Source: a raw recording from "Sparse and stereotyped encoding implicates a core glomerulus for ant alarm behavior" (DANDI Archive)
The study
The authors image odour-evoked calcium signals in the antennal lobe, the brain's first smell centre, of living clonal raider ants (Ooceraea biroi). They ask how alarm pheromones are represented across its glomeruli, and how alike this is between individuals.

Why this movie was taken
It is one of many recordings in which different ants receive alarm pheromones, general odorants or paraffin oil (negative control); it was not chosen for what it shows. Here a worker 91-98 days into adulthood gets the alarm pheromone 4-methyl-3-hexanol (3%) from 2.3 to 7.3 s. Olfactory sensory neurons express GCaMP6s (ObirOrco-QF2, 15xQUAS-GCaMP6s); their axons brighten as calcium rises. Right antennal lobe; up is lateral, right anterior, but the picture may be rotated or mirrored. Left panel: fluorescence, dim planes brightened. Right panel: rise over the first two volumes, black 0% or less to white +259%; falls are not shown, and movement or depth drift can cause speckle, patches or bright edges. Maximum projection of 8 of 33 planes (35-140 µm deep), so depth is lost; sideways movement was corrected, bleaching was not. 40 frames, about 1.2 s apart, 0-47.18 s; 0.385 µm per pixel.

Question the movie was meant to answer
Does fluorescence in the antennal lobe change around the odour pulse, and if so where, when and for how long?

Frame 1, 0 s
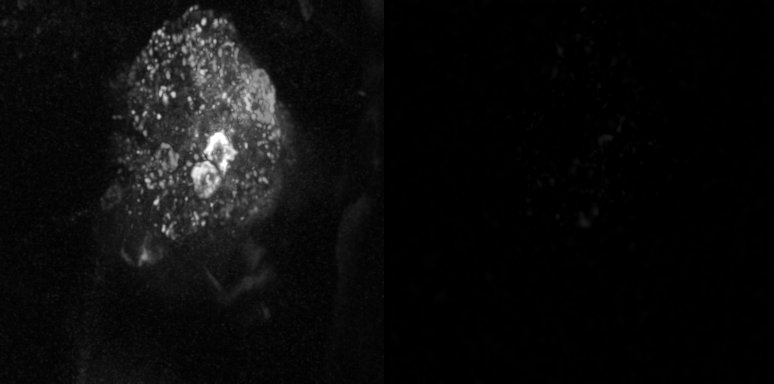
The olfactory sensory neurons of this worker send their axons from the antenna into the antennal lobe, where they end in glomeruli, balls of neuropil in which they synapse with projection neurons and local interneurons. As in other insects, neurons expressing the same odorant receptor generally converge on the same glomerulus, so an odour's identity becomes a spatial pattern of active glomeruli; ants have an expanded set, around 500 in this species. Odorant binding to receptor-Orco channels depolarises the neurons, and spikes open calcium channels in their terminals, which GCaMP6s reports with a slow decay. The experiment asks which of these inputs an alarm pheromone recruits.

The lobe is now at rest, 2.3 s before the odour. Two adjoining glomeruli stand out, at least one with a brighter rim than core, and a larger mottled one lies at the lobe's edge. Their brightness may reflect more sensor, denser axons or higher resting calcium, so it does not by itself show activity. The many small bright puncta could be axonal swellings or accumulated sensor or pigment; the frame cannot separate these. The rise map is almost black, as expected because this volume is part of its own baseline, and its faint flecks give the level of noise or movement that a real response must exceed.

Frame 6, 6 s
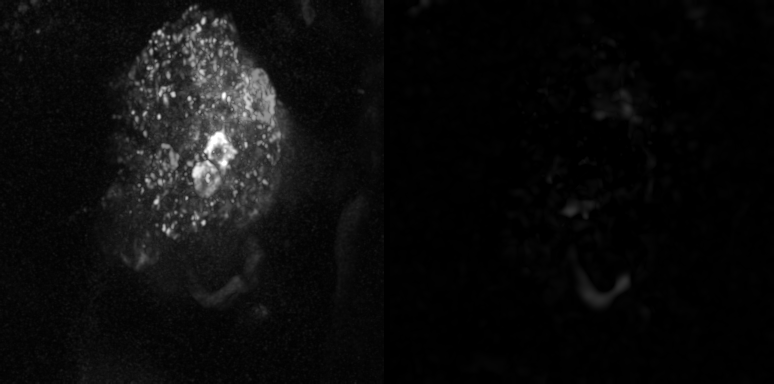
About 3.7 s into the pulse, 4-methyl-3-hexanol has not yet clearly raised calcium in any group of sensory axon terminals. A diffuse rise of about 14% sits just inside the mottled glomerulus at the lobe's edge, and one of about 15% lies beside the lower bright glomerulus. The first was already near 10% at odour onset, when speckle spread across much of the lobe, and dipped at 5 s, so it barely exceeds that disturbance. The second has grown since about 4 s, as sustained receptor firing would allow, but it lies close to a spot that flickered at baseline. Either could be the beginning of a response or tissue drift. In other recordings of 3% 4-methyl-3-hexanol, in this ant and two others, the strongest response rises mainly after 7 s, so a weak signal now is not surprising.

The two brightest glomeruli show no clear rise, supporting the view that their resting brightness is not a sign of recruitment by this odour. The strongest rise is a curved structure outside the lobe. It was already changing shape at 1 s, before the odour, so it is probably moving tissue, perhaps trachea or muscle, rather than sensory input.

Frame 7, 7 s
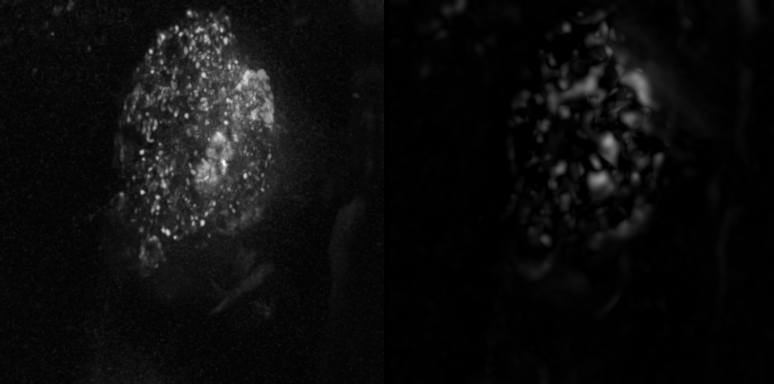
The ant's brain has probably shifted abruptly, mostly in depth, just as the odour pulse ends, so this volume cannot be read as a sudden, widespread recruitment of sensory axons. Within about 1.2 s the lobe's outline narrows and its puncta rearrange, while the two bright glomeruli dim by about a third and lose their sharp form. The curved structure outside the lobe becomes a straight streak, supporting its reading as moving tissue.

Rises now speckle the whole lobe. The strongest lie around the two bright glomeruli and as a crescent along the mottled glomerulus, as expected when bright neuropil enters places that were dimmer at baseline. A broader band inward of the mottled glomerulus is probably displaced neuropil too: in a second trial of this ant, a similar band appeared during a comparable shift some 20 s after the odour. Sensory axons may be gaining calcium beneath this movement, but the two cannot be separated here, and the site beside the lower glomerulus no longer stands out. A muscle contraction or gut movement might have pushed the brain, and one movement cannot show that the pheromone provoked it.

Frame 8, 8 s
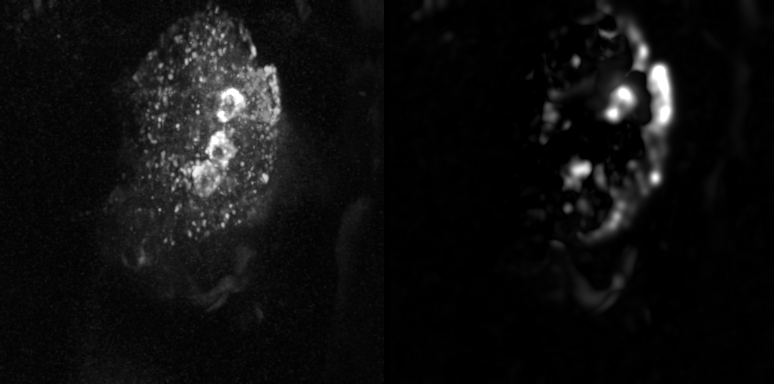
About a second after the odour ends, the sensory axons of one glomerulus are probably taking up calcium while the brain is still displaced. The lobe now shows three ring-shaped glomeruli in a chain where the previous volume showed two blurred ones. Their bright rims and darker cores fit sensory axons ending mainly around a glomerulus's periphery, a common insect arrangement.

The uppermost ring, inward of the mottled glomerulus, rises by about 140% on average. Its sharp outline appears together with the displacement, so a depth shift bringing a resting-bright glomerulus into the imaged planes could contribute. Yet the same glomerulus brightened at the same time in a second trial of this ant with this odour, when the lobe stayed in place, so recruitment by 4-methyl-3-hexanol is the likelier cause. The middle ring shows almost no rise, and the lower one mainly on one side, which could be a smaller response or partial overlap with neuropil already bright at baseline.

The strongest crescent follows the mottled glomerulus and continues along the lobe's margin, marking tissue moved outward over dark background rather than a shared calcium response. Persistence of the upper ring after the lobe settles back would favour activity.

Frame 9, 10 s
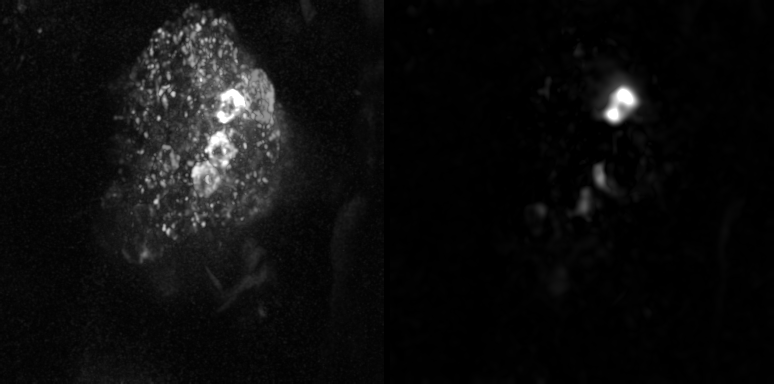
The sensory axons of one glomerulus have now very probably been activated by 4-methyl-3-hexanol, because its signal survives the movement. As the lobe regains its wider outline and the mottled glomerulus returns to its margin, the marginal crescent and nearly all the speckle vanish, confirming them as displacement. The upper ring stays in place and rises further, to about 175% on average, although a small residual depth offset remains possible.

The strongest rise covers two parts of the rim, which exceed the top of the display range, so their true peak is hidden. The core rises less, by roughly 130%, as expected if calcium enters axon terminals concentrated in the rim. The rise is still high over 2 s after the pulse, which could reflect lingering odour, continued firing or slow GCaMP6s decay.

The middle ring, bright at rest, still shows almost no rise, so recruitment looks selective. Weaker rises of about 85% along one side of the lower glomerulus and 60% just beyond it are probably smaller responses: in a second trial of this ant with the same odour, both appeared in the same places without a brain shift. The crescent could belong to another glomerulus at a different depth. Imperfect realignment may add to both.

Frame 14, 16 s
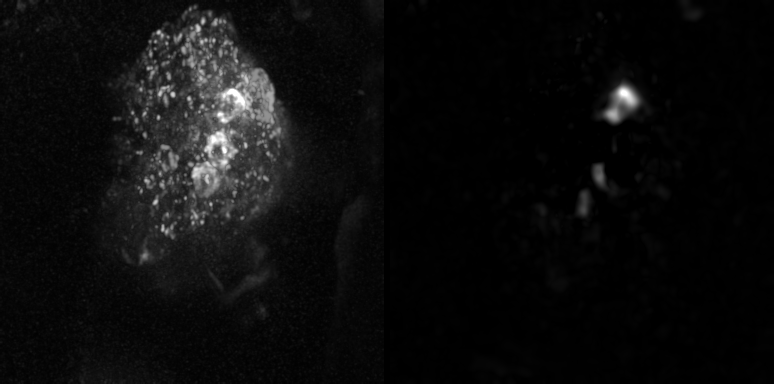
The activated glomerulus is now slowly returning toward rest, as its sensory axon terminals probably clear calcium faster than new spikes admit it. Its mean rise falls from about 175% at 11 s to about 115% while the lobe and its puncta hold their positions, which supports a calcium signal over displacement. Bleaching alone is unlikely, since the neighbouring middle ring dims far less.

The rim facing the lobe's margin stays strongest and the opposite part fades more, perhaps because its axons responded less. Almost 9 s after the pulse, a clear rise remains. GCaMP6s usually decays within a few seconds, so lingering odour or continued firing probably contributes, although a residual depth offset could add a constant part.

The crescent on the lower glomerulus and the patch beyond it have also each lost roughly a third of their rise since 10-12 s. Fading alongside the ring in a still lobe fits weaker sensory responses better than a fixed misalignment. The curved tissue outside the lobe moves briefly at 12 and 15 s without disturbing the glomerular signals.

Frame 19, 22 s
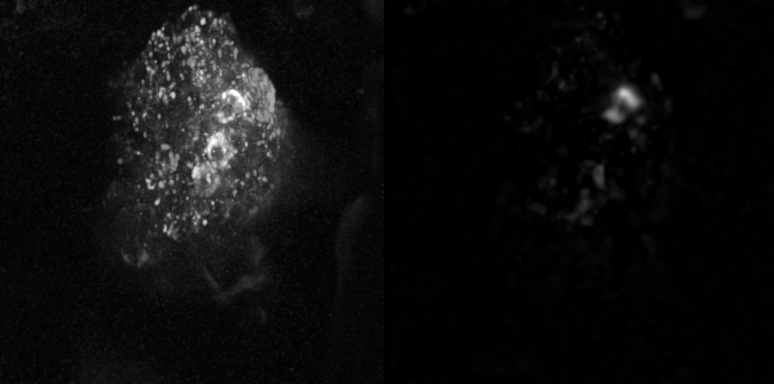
The responding glomerulus keeps losing calcium signal, but slowly: about 15 s after the pulse its mean rise is near 86%, half its peak in the map, yet still the strongest in the lobe. The two rim parts fade together around a darker core, so the activated axon terminals seem to share one slow recovery. That is long for GCaMP6s decay alone; in mouse sensory neurons its signal from a single spike decays with a time constant of about 0.7 s [PMC5898788]. Pheromone lingering at the antenna or continued receptor firing could prolong it, or part of the remaining rise may be a fixed depth offset. A return to baseline would favour the first two.

The lobe probably also drifts slightly from about 18 s, because faint specks appear among the puncta and beside the mottled glomerulus, so some of the fading may be positional. The crescent on the lower glomerulus varies between about 50 and 75% until 21 s and is near 47% now, and the patch beyond it weakens to about 34% while changing shape. Both still decline overall, as weaker responses would, with position adding the volume-to-volume changes.

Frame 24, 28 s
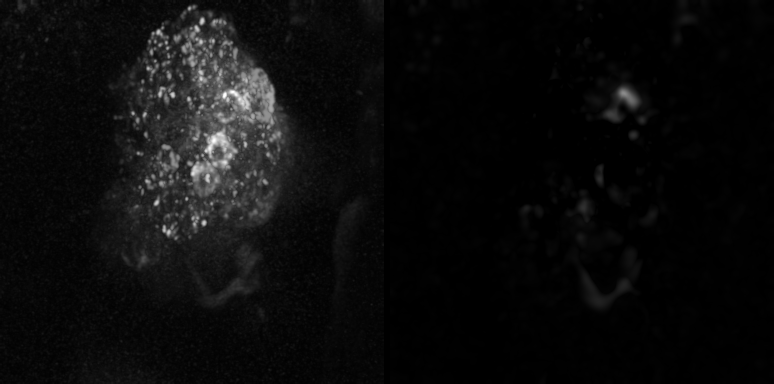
The axon terminals of the responding glomerulus continue toward rest, with a mean rise of about 46% still visible 20 s after the pulse and a core close to baseline. The rim toward the lobe's margin remains strongest, while the opposite part has now faded more. Axons on that side may have taken up less calcium or recovered sooner, but a slight tilt or depth shift of the ring could also produce the difference. The continued decline argues against a fixed depth offset explaining all of the late signal, although bleaching may contribute.

The curved tissue outside the lobe shifts repeatedly, at 23, 25 and 28 s, while the responding glomerulus stays in place, so these movements disturb the lobe only a little. The crescent on the lower glomerulus is weaker than before, at about 30-60% from 23 to 27 s, then falls to about 20% in one step as that tissue moves again, while the patch beyond it fluctuates in strength and shape. Their overall fading fits small odour responses nearing rest, but the abrupt step shows that position also affects them. No new glomerulus is convincingly recruited.

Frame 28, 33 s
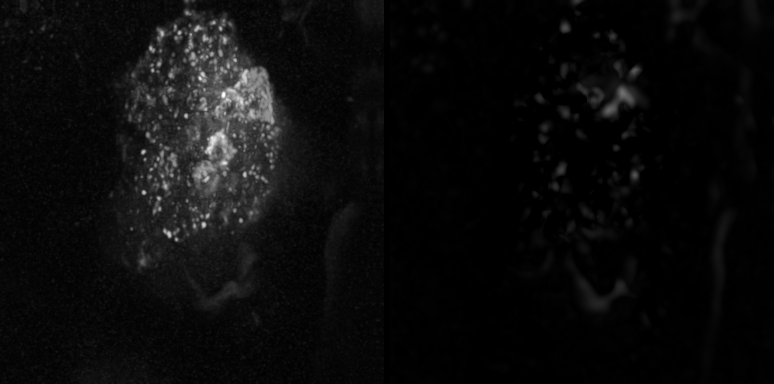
The ant's brain has shifted again, about 25 s after the odour ended. After holding nearly still until 31 s, the lobe changes within one volume: its outline narrows, the mottled glomerulus becomes angular, and many puncta rearrange. The two bright glomeruli barely move sideways, though the lower one dims, so this is probably mainly a depth shift or tilt. Such movement can therefore occur long after the odour, which weakens any inference that the pheromone provoked the first one. The speckle and the small ring beside the responding glomerulus appear with the shift and are not convincing calcium responses. The crescent on the lower glomerulus had faded almost completely by 31 s and this shift does not recreate it, as expected of a small response that has ended.

Before the shift, the responding glomerulus kept a modest rise, but from about 30 s the part of its rim facing away from the lobe's margin strengthened relative to the other. Its apparent faster fading at 28 s therefore now looks more like a slight tilt than a difference in axon recovery. The rise seen there now mixes any remaining calcium with displacement, so it cannot time the recovery.

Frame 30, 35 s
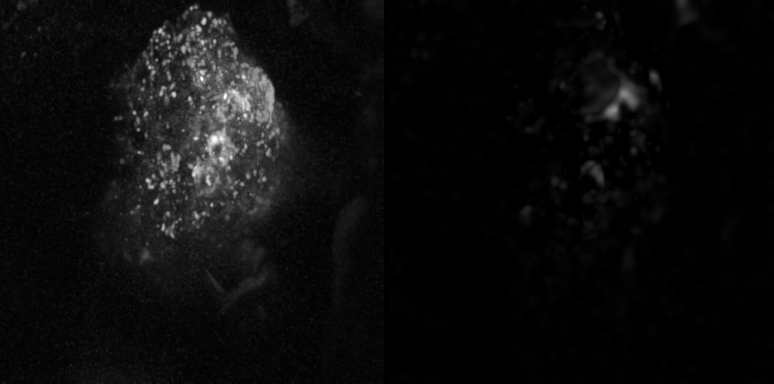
The ant's brain is settling back after the second shift, and the responding glomerulus again stands out as the main rise, nearly 28 s after the pulse. At 34 s the speckle is already weaker. By 35 s the mottled glomerulus is rounded again and the streaks outside the lobe have largely faded from the rise map, although some puncta remain displaced, so realignment is incomplete.

The two rim parts persist through this movement, which makes the rise more than a product of the latest shift. Their axon terminals may still hold raised calcium, but the mean rise steps up from about 42% at 33 s to about 60% as the tissue resettles, long after the odour, so position now supplies part of it.

A faint, broad rise inward of the ring appears over the same volumes, so it is more likely neuropil at a slightly different depth than late recruitment. A broader, differently angled arc also appears on the lower glomerulus at 35 s. Coming with the resettling, it is probably positional and does not mean that the earlier, faded crescent there has responded again.

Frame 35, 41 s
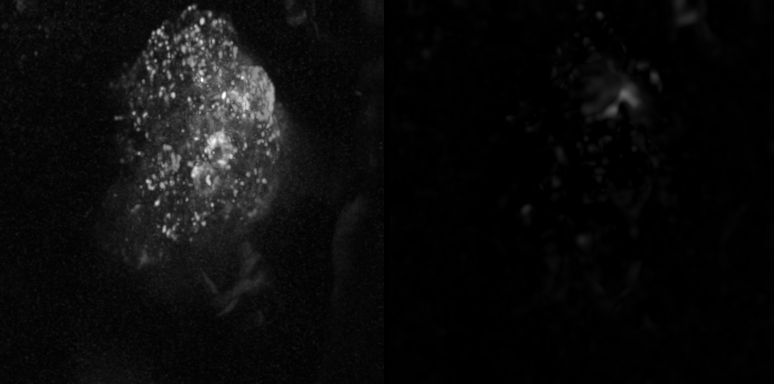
The responding glomerulus has still not returned to its baseline signal about 34 s after the pulse, but it keeps declining: its mean rise falls by about a third, from 62% at 35 s to 40%. The part of its rim facing away from the lobe's margin dims more than the other, while the core stays dark. The activated axon terminals may still be clearing calcium, but this is so long for GCaMP6s decay that lingering odour, continued firing or a residual depth offset must supply part of what remains.

The faint, broad rise inward of the ring supports some offset: it appeared around the second shift and persists to 41 s, so the lobe has probably settled at a slightly different depth or tilt rather than returning exactly.

The angled arc on the lower glomerulus shrinks at once at 36 s and is no longer distinct by 39 s, while surrounding specks keep changing, as expected of shifting alignment. The curved tissue outside the lobe moves sharply at 39 s, yet the ring's rise barely changes. No new glomerulus is convincingly recruited.

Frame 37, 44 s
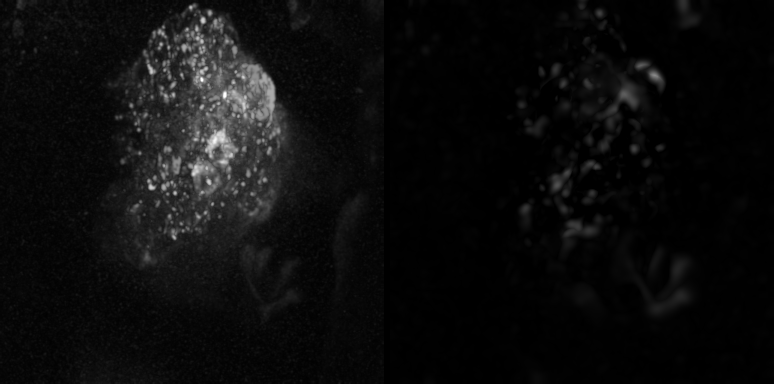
The ant's brain is shifting a third time, about 36 s after the odour ended, and more gently than before. Faint speckle gathers at 42 s and spreads through much of the lobe by 44 s, while a crescent brightens on the outer edge of the mottled glomerulus, as in the first shift. Puncta rearrange and the lower bright glomerulus loses its sharp form, so this is displacement, probably with a depth component, rather than new sensory input. The curved tissue outside the lobe moves sideways and opens into a fork in the same volume, so a shared push, perhaps from muscle or gut, may move both.

The responding glomerulus keeps a rise of about 35% on its rim around a dark core, unchanged from 42 s. Its axon terminals may still be recovering, but movement now confounds any change. The broad rise inward of the ring also keeps its mean strength, though specks now break it up, so this shift does little to separate the two.

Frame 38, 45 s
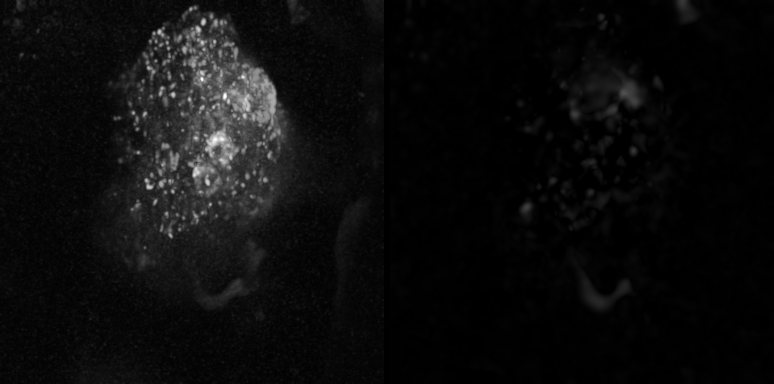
The ant's brain is settling back from the third shift, most of it within one volume. The crescent on the mottled glomerulus shrinks to a faint spot, speckle weakens across the lobe, and the two bright glomeruli regain a clearer form, confirming that the widespread rises at 44 s were displacement rather than sensory input. Specks that remain show that realignment is incomplete. The curved tissue outside the lobe closes from a fork into a hook in the same interval, which again fits a shared push, though its source is not visible.

The responding glomerulus keeps a rise of about 32% about 38 s after the pulse, strongest toward the lobe's margin. It is slightly lower than at 44 s, so the slow decline continues and the third shift seems to have changed it little. Its axon terminals may still hold slightly raised calcium, but a depth offset remains a strong alternative. The broad rise inward of the ring is as strong as before the shift, so the lobe has not yet regained its baseline depth there.

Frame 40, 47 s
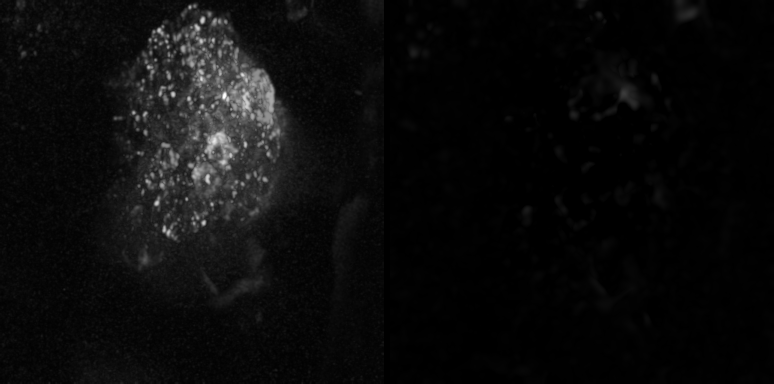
The responding glomerulus has almost returned to rest about 40 s after the pulse. Its mean rise halves from about 32% at 45 s to 16%, close to the 7-14% seen there early in the pulse. What remains lies mainly on the rim toward the lobe's margin, while the opposite part is nearly back to baseline. The lobe now seems closer to its baseline position, since most speckle fades between 46 and 47 s. Some of the last drop is therefore probably a depth or tilt offset disappearing, and little lasting calcium need be assumed. The broad rise inward of the ring nearly vanishes at 46 s and stays faint, again behaving like displaced tissue. The curved tissue outside the lobe reopens at 46 s.

Over the recording, 4-methyl-3-hexanol very probably recruited the sensory axons of one glomerulus strongly. Its rise was clear by about 10 s and declined slowly, but movement near the pulse's end hides its exact onset, the display limit hides its peak, and later shifts obscure its recovery. A crescent on the lower bright glomerulus and a patch beyond it probably responded more weakly: both faded over the next 20 s and recurred in a second trial of this ant. Such sparse recruitment fits earlier work on this species' alarm pheromones, in which only a few of about 500 glomeruli responded [PMC11265976]. Only some planes are shown, and one animal cannot establish a general code.

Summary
Olfactory sensory neurons carry odour information from the antenna to glomeruli. In their axon terminals, spikes admit calcium, which GCaMP6s reports. Before the odour, two adjoining glomeruli and a mottled marginal one were already bright. During the pulse (2.3-7.3 s), only weak rises of about 15% appeared, little above the movement noise. The brain then shifted at 7-8 s, producing false rises across the lobe and along its margin. When it settled at about 10 s, these vanished, but one ring-shaped glomerulus inward of the mottled one stayed raised, most on two parts of its rim and less in its core. Its sensory axons were very probably activated. A crescent on the lower bright glomerulus and a patch beyond it rose more weakly and were probably smaller responses. The ring's signal fell from about 175% at 10-11 s to half that by 22 s and to about 16%, near its pre-response level, at 47 s. Further shifts at 33 and 44 s again created transient false rises. The late remainder may combine slow calcium recovery with a small depth offset.

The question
The movie answers largely. Fluorescence very probably rises in one glomerulus, inward of the mottled marginal glomerulus. It is strong at 8 s but confounded by displacement, and convincing at 10-16 s, when it outlasts the movement and fades while the lobe holds still. It remains visible at 28 s, about 20 s after the pulse, and has nearly gone by 47 s. Onset is hidden by the first shift, and the peak exceeds the display range; in other recordings of this odour at 3%, in this ant and two others, the strongest response rises mainly after 7 s. Two weaker sites, the crescent and the patch, fade by about 31-33 s. Both recur in the same places in a second trial of this ant without the early shift, so they are probably responses, though position affects them. The rise at 33-45 s cannot be assigned to calcium alone, so the duration is uncertain. Isopropanol in this ant gave a broader pattern that included a rise near the ring, so specificity for the pheromone is uncertain, and no paraffin oil trial was available for comparison.

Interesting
1. The responding glomerulus takes about 11 s to lose half its rise, far longer than the roughly 0.7 s decay constant of GCaMP6s after one spike in mouse sensory neurons [PMC5898788]. Similarly slow recovery in a second trial and in other ants makes me fairly confident that it is real. Odour may linger, or receptors may keep firing. Measuring odour at the antenna, recording sensory spikes and adding a calcium-independent fluorophore to track depth would separate these.

2. The two resting-bright glomeruli dim by about 25-35% over the recording, while puncta lose only about 10% and the mottled glomerulus almost nothing. They also dimmed in the second trial of this odour, but brightened with isopropanol, so uniform bleaching is a poor explanation. Spontaneous firing could have fallen, perhaps through inhibition. Confidence is low, because the dimming is gradual and depth offset remains possible. Paraffin oil trials and a map of falls in individual planes would test this.

3. The brain shifts repeatedly, at least once together with the curved tissue outside the lobe. Muscle or gut contractions may push both. I am confident of the movement, but not of its source or any link to the odour. Filming the body during odour and control trials would test both.

